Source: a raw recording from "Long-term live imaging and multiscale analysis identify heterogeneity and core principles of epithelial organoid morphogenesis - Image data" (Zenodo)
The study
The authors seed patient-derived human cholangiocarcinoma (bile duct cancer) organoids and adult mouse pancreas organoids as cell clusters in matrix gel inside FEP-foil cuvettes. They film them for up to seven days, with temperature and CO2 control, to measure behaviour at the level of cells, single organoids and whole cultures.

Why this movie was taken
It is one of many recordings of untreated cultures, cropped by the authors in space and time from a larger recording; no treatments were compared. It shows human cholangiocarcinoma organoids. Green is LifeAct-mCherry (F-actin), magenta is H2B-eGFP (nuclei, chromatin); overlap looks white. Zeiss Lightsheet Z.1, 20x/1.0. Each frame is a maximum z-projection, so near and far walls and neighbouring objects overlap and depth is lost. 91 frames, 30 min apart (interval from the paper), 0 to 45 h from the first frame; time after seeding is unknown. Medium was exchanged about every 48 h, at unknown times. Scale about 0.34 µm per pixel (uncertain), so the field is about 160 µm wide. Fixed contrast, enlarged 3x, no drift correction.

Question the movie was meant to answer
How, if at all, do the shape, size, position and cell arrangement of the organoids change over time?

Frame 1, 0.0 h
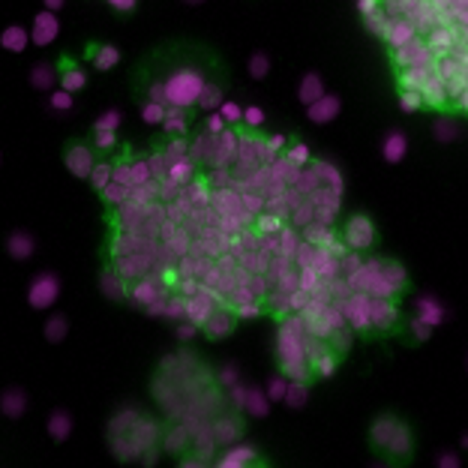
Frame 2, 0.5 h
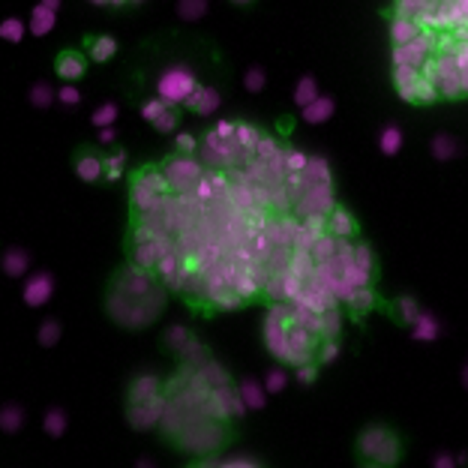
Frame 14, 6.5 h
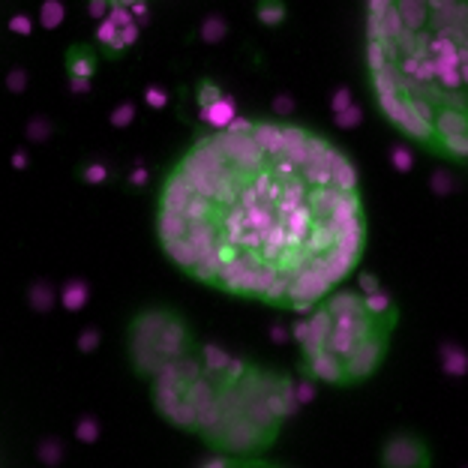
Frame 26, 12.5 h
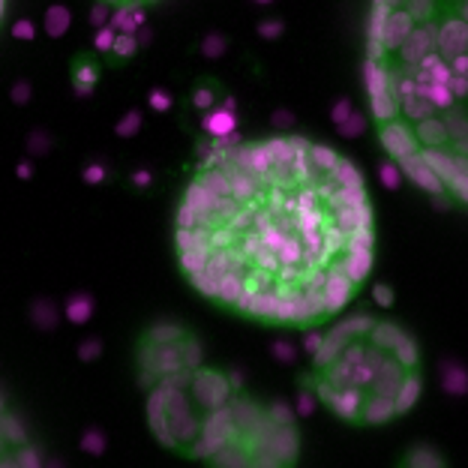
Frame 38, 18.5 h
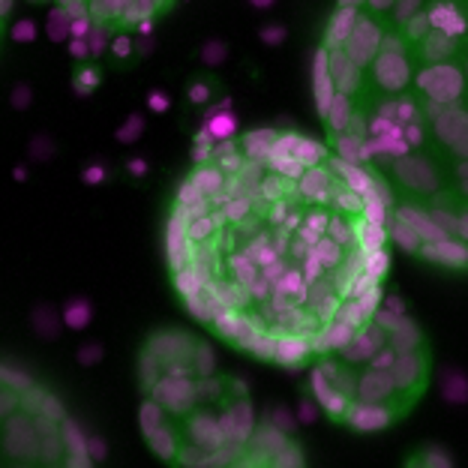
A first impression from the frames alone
An outlying cell appears to crawl over the small organoid and vanish into the cleft just before that organoid hollows. Frames: at 0.5-1.0 h an actin-rich strand tethers an outlying cell to the retreating lobe. From 2.5 to 6.5 h a bright nucleus with a LifeAct-rich protrusion sits on the outer surface of the small organoid. At 7.5 h a similar bright nucleus lies in the cleft between the two organoids, and by 9.0 h no separate cell is left there. A second, dimmer cell beside it instead becomes a small, speckled body that stays outside for hours. The notes follow the lobes, not these single cells. Inference: one cell re-inserts into an epithelium while its neighbour dies or is left behind. Late recruitment of single cells would change how clonal growth of such organoids is read. The small organoid hollows from about 8.5 h; the timing may be coincidence.

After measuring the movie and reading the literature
A cell outside an organoid re-enters its wall
Of six cells left outside bile duct cancer organoids, one was seen from the side slipping back into the wall of a hollow organoid, and another crawled over a small organoid until it could not be told whether it had gone in, died or was merely lying over it.

The claim I keep is narrow: of 6 outlying or bulging cells with a visible actin body, 1 inserts into an organoid wall in side view. The other tests the finding needs, depth in z-stacks and mixed colours, cannot be run on these projections.

When the cluster in hCCAO_01 rounds up, two cells beside the small lower-right organoid meet different fates. The first reader saw the events but probably joined the wrong cells at the start. The tethered cell at 0.5-1.0 h has a dim nucleus (26-27) and matches the dim neighbour that becomes a speckled body and stays outside to at least 16.5 h. The bright cell (63-90) appears at 1.5-2 h at the edge of the retreating lobe.

The bright cell is motile. It stays linked to the small organoid by a LifeAct-positive body, reverses at about 6 h with an actin cap at its rear, and follows the organoid's contour. Its median speed is 11.7 µm/h against about 1.5 for the dim cell and a loose nucleus, although those also made fast early steps during contraction. It does not vanish in the cleft: it is at the left margin at 8.0 h. By 8.5 h it is at 0.59 of the radius and one more large bright nucleus is counted inside. It could be in the wall, on a face, or dead in the lumen; maximum projection alone could produce the apparent entry. Inner actin outlines precede its arrival, so a link to hollowing is unsupported. The two organoids touch at 0 h, so nothing follows for clonality.

The better evidence is in hCCAO_02. A cell bulging from the cluster at 0 h sits as a sphere on the organoid while it hollows. At 9.5 h, side-on, its nucleus stretches through a waist into the wall. By 10.5-11 h a long nucleus lies in the wall and a nucleus-free actin bleb shrinks outside over about 2 h. Overlap alone would hardly give the waist and bleb. Against it, measured depth is not monotonic, nuclear brightness dips and then jumps as it overlaps another nucleus, and the cell may never have fully detached.

Of the remaining four cells, three do not return visibly (one stays out, one detaches and shrinks, one fades) and one is ambiguous. A loose nucleus in hCCAO_03 appears inside merely because the wall overgrows or drags it.

The source passages read report contraction, cluster migration, fusion and dormant single cells, not single-cell return. Rounded cells are known to reintegrate in zebrafish epidermis (PMC8496789). What is left is a new setting, seen once; mechanism, junctions and survival are untested.

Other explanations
1. The crawler stays on the front or back face and is only projected inside. For: maximum projection removes depth, and a loose nucleus in hCCAO_03 ends inside the outline when the organoid overgrows or drags it. Against: that control has no visible actin body and moves with the wall. About 0.4 for hCCAO_01, 0.1 for hCCAO_02.
2. The crawler dies, or is engulfed and joins lumen debris. For: compact bright nucleus, brighter at 7-8 h (overlap also adds light), then indistinguishable from condensed nuclei. Against: motile, with actin, until about 7 h. About 0.25. In hCCAO_02 the nucleus elongates and does not visibly fragment; about 0.1.
3. Passive transport by rotation or expansion. For: such organoids rotate; the dim cell and a loose nucleus also had fast early steps during contraction. Against: after 4 h the dim cell beside it stays nearly put while the bright cell reverses. Below 0.15.
4. Mistaken identity between 30-min frames. The track from 2.0 to 8.0 h has no competing bright nucleus outside; the 8.0-8.5 h link fits prior speed (16.8 µm/h) and the body count. Origin before 2 h is less certain.
5. The cell never left the epithelium. In hCCAO_02 it was part of the cluster at 0 h and a thin attachment may persist, making this retraction of a protruding cell; about 0.4. In hCCAO_01 the central and small organoids were touching parts of one mass at 0 h, so a crossing between them is not recruitment from an independent organoid.

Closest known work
Nearest opened: PMC8496789 (passages read). Rounded zebrafish peridermal cells in a myosinVb mutant are reintegrated; it also cites fly work where misplaced rounded cells reintegrate through Neuroglian and Fasciclin-2. Same: a rounded cell returns to an epithelium. Left as new: an untreated human cancer organoid, a cell on the outer side of a hollow monolayer, and the remnant actin bleb.
PMC7903752 (source, passages read): clusters contract, migrate and fuse; groups of cells, not single-cell entry.
PMC6514079 (passages read): chicken intestinal organoids migrate at 10-20 µm/h and fuse; whole organoids.
PMC5051642 (keyword passages): single Twist1-positive cells leave mammary organoids; opposite direction, and no passage returned on rejoining.
PMC11075550 (abstract in search only): Fas2/Nrg drive reintegration of cells born out of the plane in fly follicle epithelium.

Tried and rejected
Tethered cell = crawler: less likely on nuclear intensity. Entry triggers hollowing: inner actin outlines precede entry. Following the crawler to a named wall cell after 9 h: failed, bright bodies exchange identity. hCCAO_03 loose nucleus as a second insertion: rejected, no visible actin body and overgrown or dragged by the wall. hCCAO_03 bulging cell at 27.5-30 h: unclear, lost among bright specks at 30-33 h. Lower-left tethered cell in hCCAO_02 detaches and shrinks to a small nucleus. Outline depth in hCCAO_02 before 8.5 h is invalid because the opening keeps part of the attached cell, and later values are not monotonic. Clonality claim: dropped, the two organoids touch at 0 h. Last literature search refused for quota; the literature check is limited. No further pixel test was run after the first submission because the call limit was nearly reached.

